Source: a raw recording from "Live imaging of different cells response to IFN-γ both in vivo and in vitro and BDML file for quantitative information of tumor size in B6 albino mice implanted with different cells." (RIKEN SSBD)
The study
Mouse tumour cell lines carry a two-promoter interferon sensing probe (ISP) and are imaged in culture and, as implanted tumours, in mice. Interferon-responsive elements (GAS or ISRE) drive an mCherry-Akaluc fusion; the constitutive PGK promoter drives a nuclear reference, Turquoise-GL.

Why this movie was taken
It is one field from the untreated arm of a proliferation assay; no IFN-gamma was added. Panc02 pancreatic adenocarcinoma cells stably carrying the ISRE version were filmed in a glass-bottom 96-well plate. Left: DIC, shading removed. Right, same 327 µm wide field: cyan, nuclear Turquoise-GL; red, ISRE-driven mCherry-Akaluc, lightly smoothed; overlap looks whitish. Widefield, 40x, one plane, 0.64 µm per original pixel. Eleven frames, nominally 2 h apart, from 0 to 20.6 h (first gap 2.6 h); time since plating is unknown. Contrast is fixed per channel, but red has few counts and is stretched far more than cyan, so visible red need not mean stimulation. No registration, fluorescence background or bleaching correction. Single cells cannot always be followed between frames.

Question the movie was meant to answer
Without added IFN-gamma, how do cell number, cell arrangement and the two reporter signals behave over about 20 h?

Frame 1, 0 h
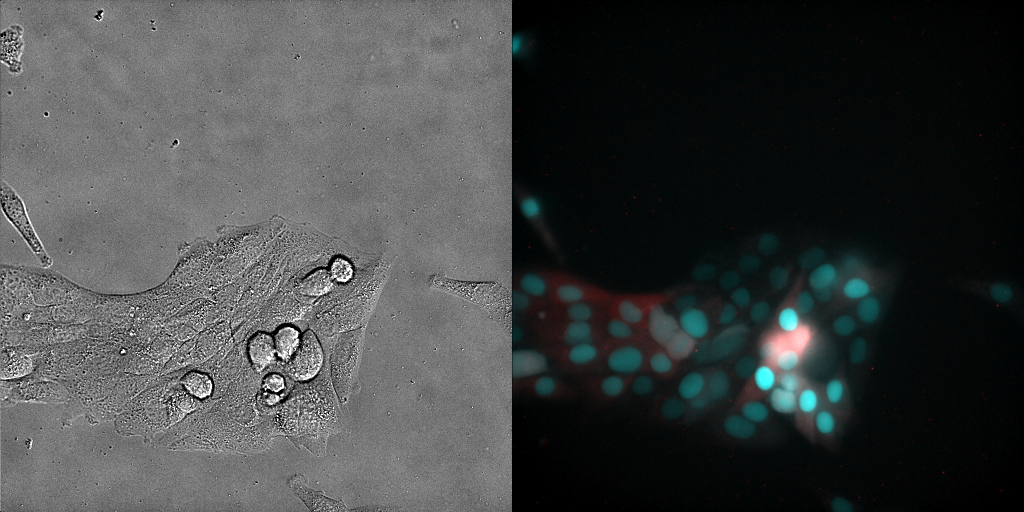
Panc02 pancreatic tumour cells are growing as a cohesive island on glass, with thin spread margins facing open substrate and a few elongated single cells outside it. Each cell carries two readouts. The PGK promoter makes nuclear Turquoise-GL continuously, marking cells and their expression level, while ISRE elements make mCherry-Akaluc when interferon signalling is active. In other cells, ISREs respond mainly to STAT1-STAT2-IRF9 downstream of type I interferon, and to IFN-gamma largely through induced IRF1. With no IFN-gamma added, this field tests how the cells grow and how much the reporter drifts or leaks by itself.

The sheet is already crowded inside, and its nuclei differ widely in Turquoise-GL, probably reflecting differences in transgene integration or silencing. mCherry is uneven too: one group of cells in the sheet shows a moderate cytoplasmic signal, and the strongest signal lies at a cluster of rounded, refractile cells, while many neighbours show almost none. This suggests basal expression that differs between cells or clones, although rounded cells are thick and the channel is strongly stretched, so brightness there overstates promoter activity. The rounded cells could be mitotic, dying or loosely attached on top of the sheet; one frame cannot distinguish these.

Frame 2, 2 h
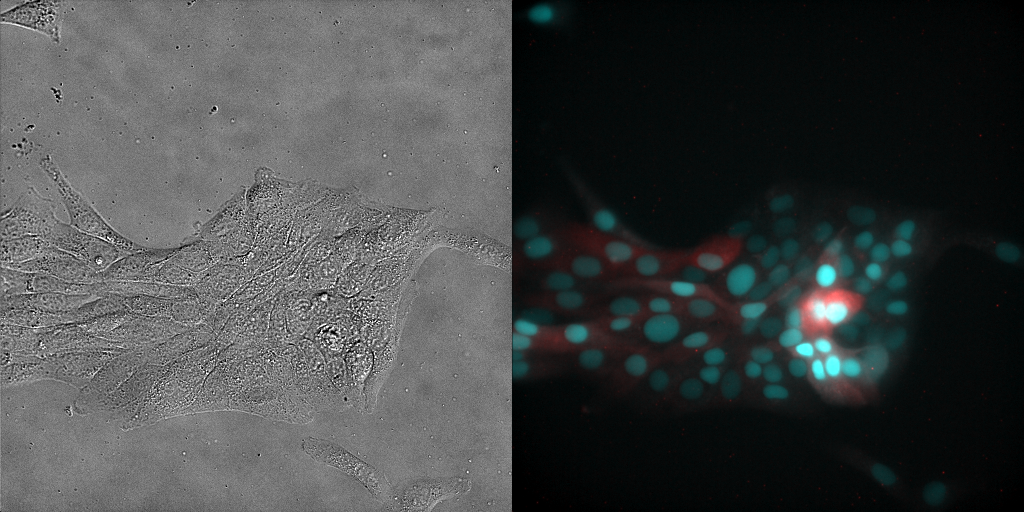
Several of the rounded cells were probably dividing, which narrows the earlier list of explanations. Over this first gap of about 2.6 h, nearly all the refractile spheres flatten into the sheet. Where the strongest mCherry cell had diffuse Turquoise-GL and no clear nucleus, as expected once the nuclear envelope opens in mitosis, two bright nuclei now lie side by side, with more small, close-set nuclei below. Respreading of loosely attached cells could explain some of this, and a dark granular remnant may be a dying cell.

The field itself has shifted, since debris moves with the island, so the extra nuclei at its far end do not measure growth. Beyond that shift, an elongated single cell appears to have crawled some 35 µm to the sheet edge, and another now touches the opposite margin.

mCherry stays in the same two regions without sheet-wide induction, fitting uneven basal expression that daughters would inherit with the cytoplasm.

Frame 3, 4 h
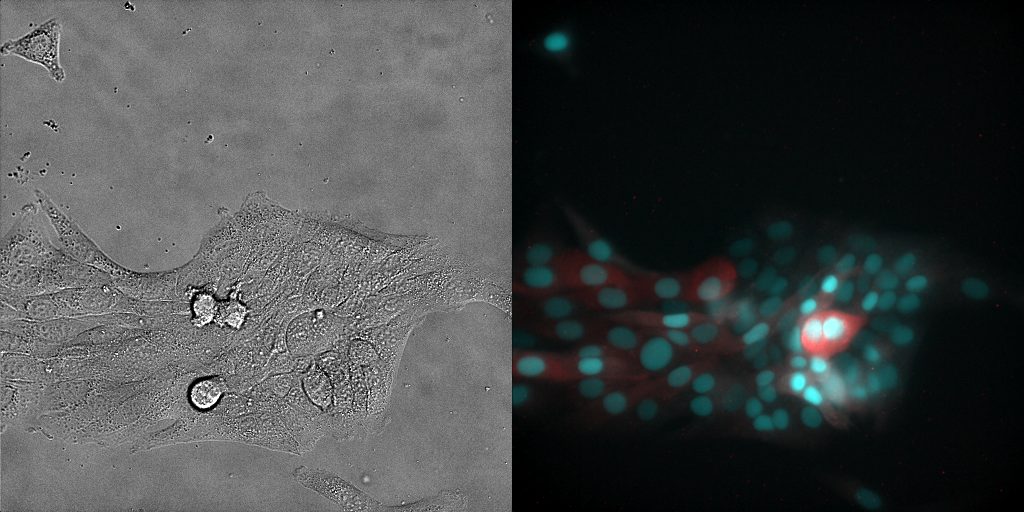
Proliferation continues in the untreated sheet, and this interval catches a division in progress. Two rounded cells sit pressed together with retraction fibres at their edges, and Turquoise-GL there is only a paired haze. After allowing for another field shift of about 20 µm, this is where a cell with a large, bright nucleus lay at 2 h. That cell probably entered mitosis from G2, lost its nuclear envelope and split, with the reporter not yet re-imported. A separate smooth sphere without a sharp nucleus is probably in earlier mitosis. Near the mCherry cluster, two smaller bright nuclei flank the former site of one, suggesting another division, though neighbours may have rearranged.

The strongest mCherry pair has flattened, but its nuclei appear to share one cytoplasm, so it may be binucleate rather than two separated daughters. The elongated cell at the far margin advances roughly 18 µm and broadens its contact. mCherry shows no new induction.

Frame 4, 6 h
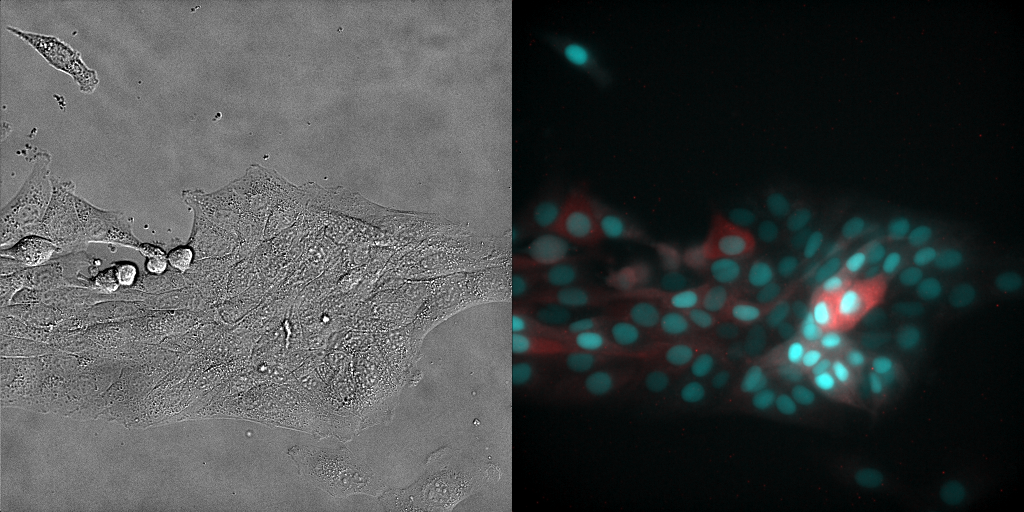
The untreated sheet keeps proliferating, and the 4 h division is now resolved. Allowing for a field shift of about 16 µm, two matched Turquoise-GL nuclei lie where the rounded pair was, so the daughters have rebuilt nuclei, re-imported the reporter and flattened. The separate sphere has also flattened, but dim nuclei there leave its division uncertain.

Near the upper margin, two more cells have probably divided: two interphase nuclei have given way to two pairs of small rounded cells with diffuse Turquoise-GL, consistent with late mitosis. Loss of their spread area, together with a neighbour shifting outward, may explain the new cell-free gap beside them. Death is less likely for such paired cells, but later respreading should decide.

In the strongest mCherry cell the nuclei move from about 12 to 19 µm apart, favouring separating daughters, though no boundary is clear. The isolated cell becomes spindle-shaped and crawls about 24 µm toward the sheet. mCherry remains in the existing groups, without wider induction.

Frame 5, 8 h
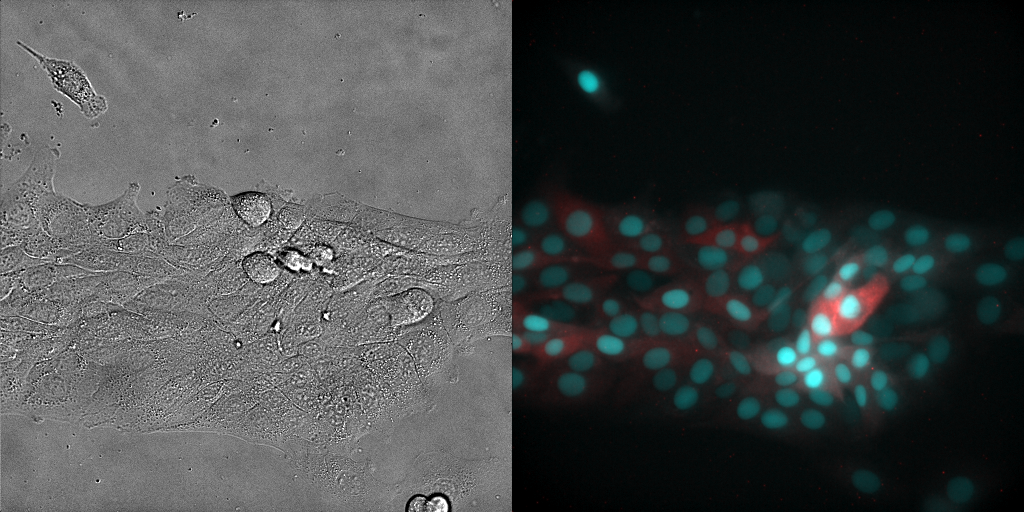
The sheet has resealed its margin by dividing and respreading, which supports the 6 h reading of late mitosis rather than death. The two pairs of small rounded cells are gone, about four small, dim Turquoise-GL nuclei occupy that region and the gap is closed, so the daughters have probably rebuilt nuclei and spread.

Beside them, the mCherry-positive marginal cell has probably divided too: its single nucleus is replaced by two smaller ones, about 16 µm apart, within mCherry-containing cytoplasm. That inheritance can enlarge a positive patch without any new interferon signal.

Three more cells have rounded, and their Turquoise-GL is a faint haze without a sharp nucleus, consistent with mitotic entry. The granular, irregular cluster between them may be a blebbing or dying cell; its fate is unclear. A refractile doublet below the sheet, partly cut off by the field edge, carries the same kind of dim Turquoise-GL haze and no sharp nucleus, so it is probably dividing, though loose attachment is not excluded.

The isolated cell crawls about 15 µm further toward the sheet. mCherry shows no wider induction.

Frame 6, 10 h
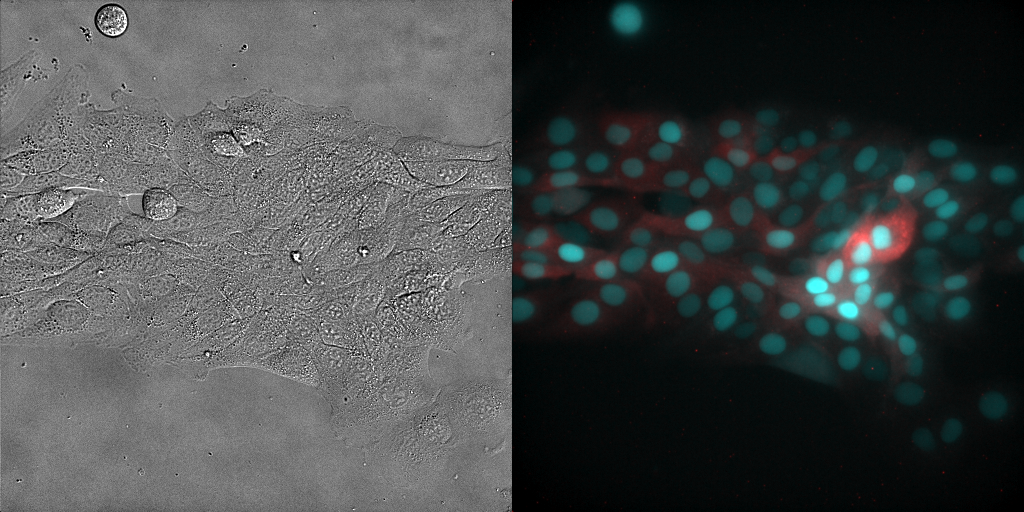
The untreated sheet is still cycling, and the isolated cell now appears to be entering mitosis too. After a field shift of about 50 µm, the spindle-shaped cell has become a smooth sphere close to its old site, with Turquoise-GL filling it, as expected once the nuclear envelope opens. It has therefore stopped crawling to round up.

The refractile doublet from 8 h was probably a dividing pair: two small nuclei now lie in flattened cells near that site. None of the three rounded cells is still round at its old site; these places are flat, with small, dim nuclei nearby, while new rounded cells appear elsewhere. The granular cluster between them is also gone, so it either respread or detached. A lower-margin cell has lost its distinct nucleus and shows diffuse Turquoise-GL while still flat, perhaps early mitosis or nuclear envelope rupture.

The two mCherry-positive nuclei near the upper margin separate from about 16 to 29 µm, each keeping reporter around it, supporting inheritance. In the brightest pair the nuclei draw closer, from about 22 to 16 µm, which weakens my separation reading; binucleation remains possible. mCherry shows no sheet-wide induction.

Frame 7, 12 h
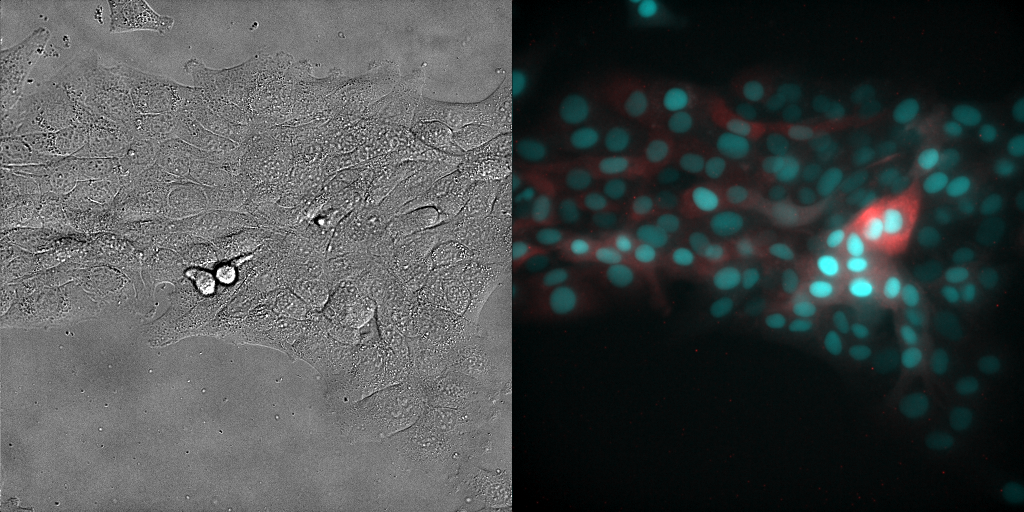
The untreated sheet keeps dividing, and the isolated cell has now left mitosis: after a field shift of about 16 µm, its sphere has become a flat cell with Turquoise-GL back in a nucleus. A second nucleus is partly visible at the field edge, suggesting division.

Most of the other rounded cells have respread. At the lower margin, two small nuclei flank the former site of one large nucleus, probably daughters. Several small nuclei now lie near the cell with diffuse Turquoise-GL, favouring mitosis over rupture, though lineage is uncertain. Another cell has rounded there with hazy Turquoise-GL. A mid-sheet cell has lost its distinct, bright nucleus while staying flat and curved, perhaps through nuclear envelope rupture or mitosis. The new refractile doublet may be dividing, dying or loosely attached.

The brightest mCherry cell's nuclei now almost touch, about 13 µm apart centre to centre, with no clear boundary between them. This fits binucleation but does not show it, because mCherry is concentrated beside one of the nuclei and two overlapping cells could look alike. The upper mCherry pair separates from about 29 to 39 µm. No sheet-wide induction appears.

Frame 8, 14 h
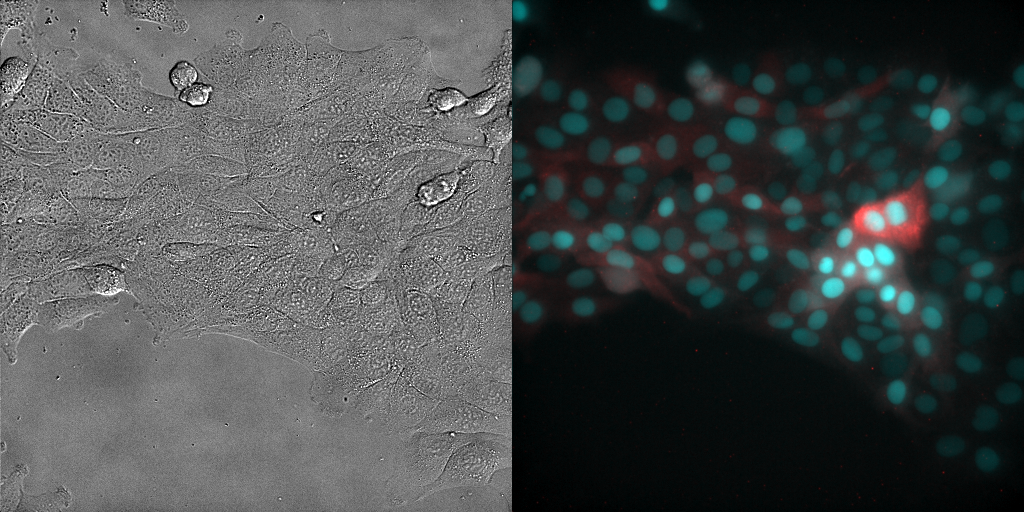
The untreated sheet continues to divide and spread, with mitotic rounding at several sites. Two joined spheres at the upper margin carry diffuse Turquoise-GL and mCherry, consistent with late division. A lower-margin cell has rounded with similar haze beside a new notch, probably opened as it retracted. A granular rounded cell near the opposite side could be mitotic or dying. Elsewhere, thin cell fronts advance the upper margin roughly 12 µm beyond the field shift.

The curved cell noted at 12 h was probably in mitosis, not suffering nuclear envelope rupture. It and its neighbour with one large, bright nucleus give way to four small nuclei, which fall most simply into two pairs, each about 25 µm apart; each of the neighbour's probable daughters holds about half of its total Turquoise-GL. The pair at the curved cell's site lies in mCherry-positive cytoplasm, so the reporter passed to both. The bright Turquoise-GL cluster gains about two nuclei. The 12 h refractile doublet is gone, through respreading or detachment.

The strongest mCherry region keeps two nuclei about 14 µm apart, but its reporter is clearly brighter around one than around the other. A freely mixed shared cytoplasm would tend to even this out, so two adjoining cells are now at least as likely as one binucleate cell, unless thickness explains it. The upper mCherry pair appears to separate from 39 to 57 µm. mCherry remains patchy, without sheet-wide induction.

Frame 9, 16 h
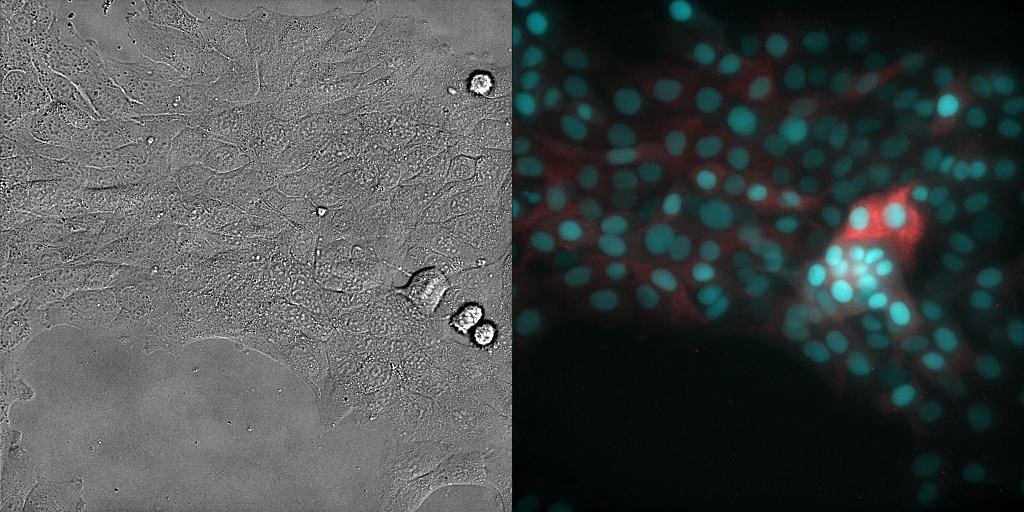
The untreated sheet keeps growing, and several 14 h mitoses now look completed. At the upper margin, the joined spheres give way to two small nuclei about 17 µm apart. The granular rounded cell near the opposite side was probably mitotic rather than dying, because small, close-set Turquoise-GL nuclei now line up near its site. The lower-margin cell has respread and closed its notch, though its daughters are unclear. The upper front advances by more than 10 µm beyond the field shift and appears to join a formerly separate cell.

In the bright Turquoise-GL cluster, smaller nuclei replace larger ones, a gain of about two. New refractile cells lack obvious Turquoise-GL, so they may be weak expressers, out of focus or dying.

The strongest mCherry cell spreads; its nuclei move from about 15 to 22 µm apart and its outline indents between them. This weakens the binucleation reading, since two abutting cells could look alike. The upper mCherry pair appears to separate from 57 to 68 µm. mCherry stays patchy, without sheet-wide induction.

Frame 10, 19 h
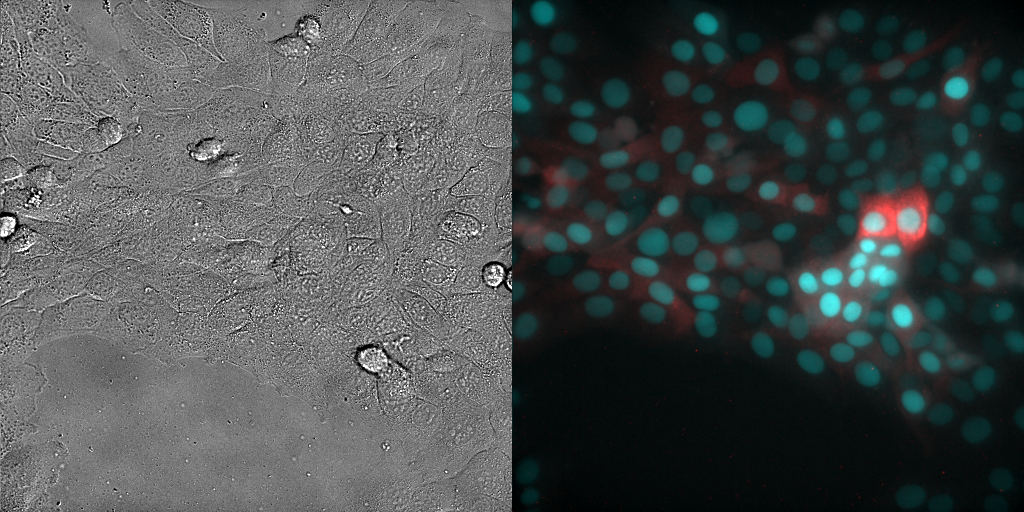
The untreated sheet now has more cells rounded or loosely attached at once than in recent frames. Refractile, often paired cells sit at the upper margin, within the sheet and near the lower margin, and several of them carry weak, diffuse Turquoise-GL and mCherry without a sharp nucleus. Mitosis with an open nuclear envelope probably explains many. Some are granular and irregular, though, so crowding-related extrusion or death is possible, and autofluorescence could add to both channels. Whether they respread should decide.

The brightest mCherry region now shows a boundary between its nuclei, still about 23 µm apart: mCherry drops abruptly there, the outline is notched, and a cell border lies in the same place in DIC. This supports two abutting cells, perhaps sisters that separated slowly, over one binucleate cell.

The bright Turquoise-GL cluster keeps about eleven nuclei but spaces them out, so its cells are spreading rather than adding nuclei. The upper mCherry pair appears to separate from 68 to 81 µm. mCherry stays patchy; extra signal over rounded cells may reflect thickness, not ISRE induction.

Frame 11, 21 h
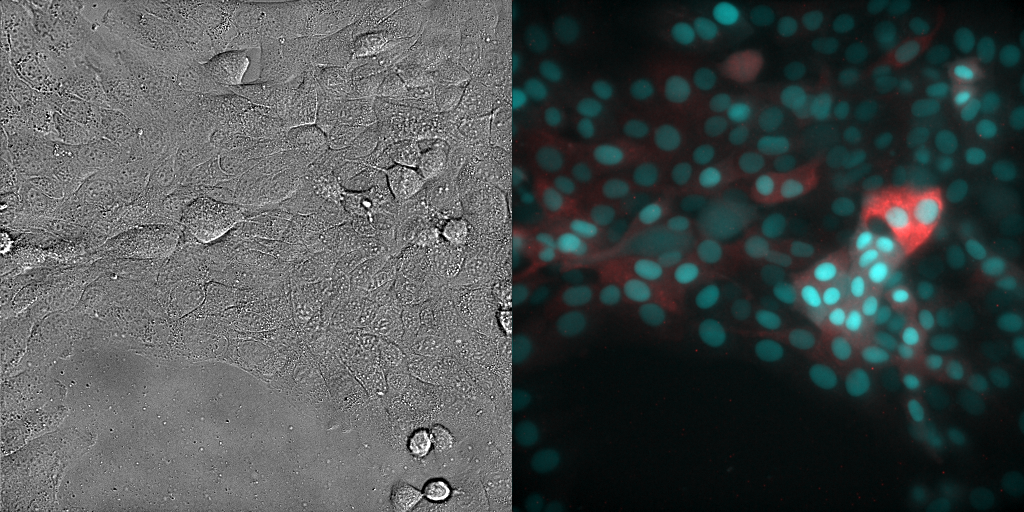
The untreated sheet is still dividing at the last frame, and most rounded cells from 19 h have flattened, favouring mitosis or reattachment over widespread death. A bright nucleus near the upper side gives way to two smaller ones about 16 µm apart, and another beside the bright Turquoise-GL cluster seems to have divided similarly, its two smaller nuclei about 26 µm apart. Mid-sheet, two large nuclei become broad Turquoise-GL haze in swelling cells, probably as their envelopes open for mitosis. New rounded pairs at the lower margin remain unresolved.

One cell of the upper mCherry pair may also be rounding up, with mixed Turquoise-GL and mCherry. If it was born near 8 h, that is a cycle of only about 13 h, so its lineage is uncertain.

The brightest mCherry region is again continuous above and below its nuclei, now about 19 µm apart, so the boundary seen at 19 h has not lasted in the reporter signal. Overlapping cells could hide it; two abutting cells and one binucleate cell both remain possible. mCherry ends patchy, without sheet-wide induction, fitting uneven basal expression partly inherited through division.

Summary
Panc02 cells grow as a cohesive sheet that expands by division and spreading at its margin. PGK-driven Turquoise-GL marks nuclei and disperses when the envelope opens in mitosis; ISRE-driven mCherry-Akaluc reports promoter output. The rounded cells at 0 h mostly flattened by 2 h. A rounded pair at 4 h became two matched nuclei at 6 h. Small rounded pairs beside a marginal gap at 6 h had given way to flat cells by 8 h, closing the gap. An isolated cell crawled toward the sheet, rounded at 10 h and was flat at 12 h with a second nucleus nearby, probably its daughter. Between 12 and 14 h two neighbouring mid-sheet cells gave way to four small nuclei. Division continued at 16 h; many cells were rounded at 19 h, and most had flattened by 21 h. The sheet became a crowded layer around a remaining lower gap. mCherry stayed patchy: one very bright region persisted throughout, and a positive marginal cell probably divided by 8 h, passing reporter to both daughters.

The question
The movie answers this partly. Cell number clearly rises: on the glass that stays in view throughout, detected nuclei go from about 39 at 0 h to 106 at 21 h (41 to 142 in the whole field). Cells crawling or spreading into that area add to the count, so this gives no doubling time. Resolved divisions (4-6 h, 6-8 h, 12-14 h) and the growing bright Turquoise-GL cluster support real proliferation. The island becomes a denser, wider sheet (0, 10, 21 h). Turquoise-GL persists, uneven between cells and diffuse in mitosis, with a typical nuclear level that hardly changes. mCherry remains patchy without sheet-wide induction: its displayed median around nuclei stays near 30 of 255, from 31 at 0 h to 28 at 21 h, consistent with basal expression. Two other untreated fields are also patchy, and in one the median rises from 52 to 68, so modest drift without added IFN-gamma can occur. The stretched display, lack of background correction and absence of a treated comparison here prevent measuring small drift or IFN-gamma responsiveness.

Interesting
1. The two reporters mostly rise together: cells with brighter Turquoise-GL tend to have more mCherry around the nucleus, which a shared transgene dose could produce, although glow between neighbours inflates this. Two exceptions suggest something more. The mCherry-brightest nuclei have Turquoise-GL no higher than the adjacent bright cluster, slightly lower at 16-21 h, yet about twice its mCherry; and the isolated cell has above-median Turquoise-GL with almost no mCherry. Local chromatin or endogenous interferon signalling could explain them. Confidence is moderate. Sort the populations, measure copy number and ISGs, and block IFNAR or JAK.

2. The brightest Turquoise-GL nuclei stay small and clustered, increasing from roughly eight at 6 h to a dozen or more at 21 h, with a faint shared haze. This is probably a cohesive clone; a syncytium is possible. Confidence is moderate for persistence and low for the cause. Use a membrane marker, multicolour lineage labels and frames every 5-10 min.

3. The brightest mCherry region keeps two nuclei, whose spacing varies between about 12 and 23 µm. Its reporter is unequal around them at 14 h and a boundary shows at 19 h, favouring two abutting sisters, but the signal is continuous again at 21 h, so a binucleate cell, perhaps after failed cytokinesis, is not excluded. Confidence is low. Membrane imaging, confocal stacks or photobleaching one half would separate these; DNA content would show ploidy.

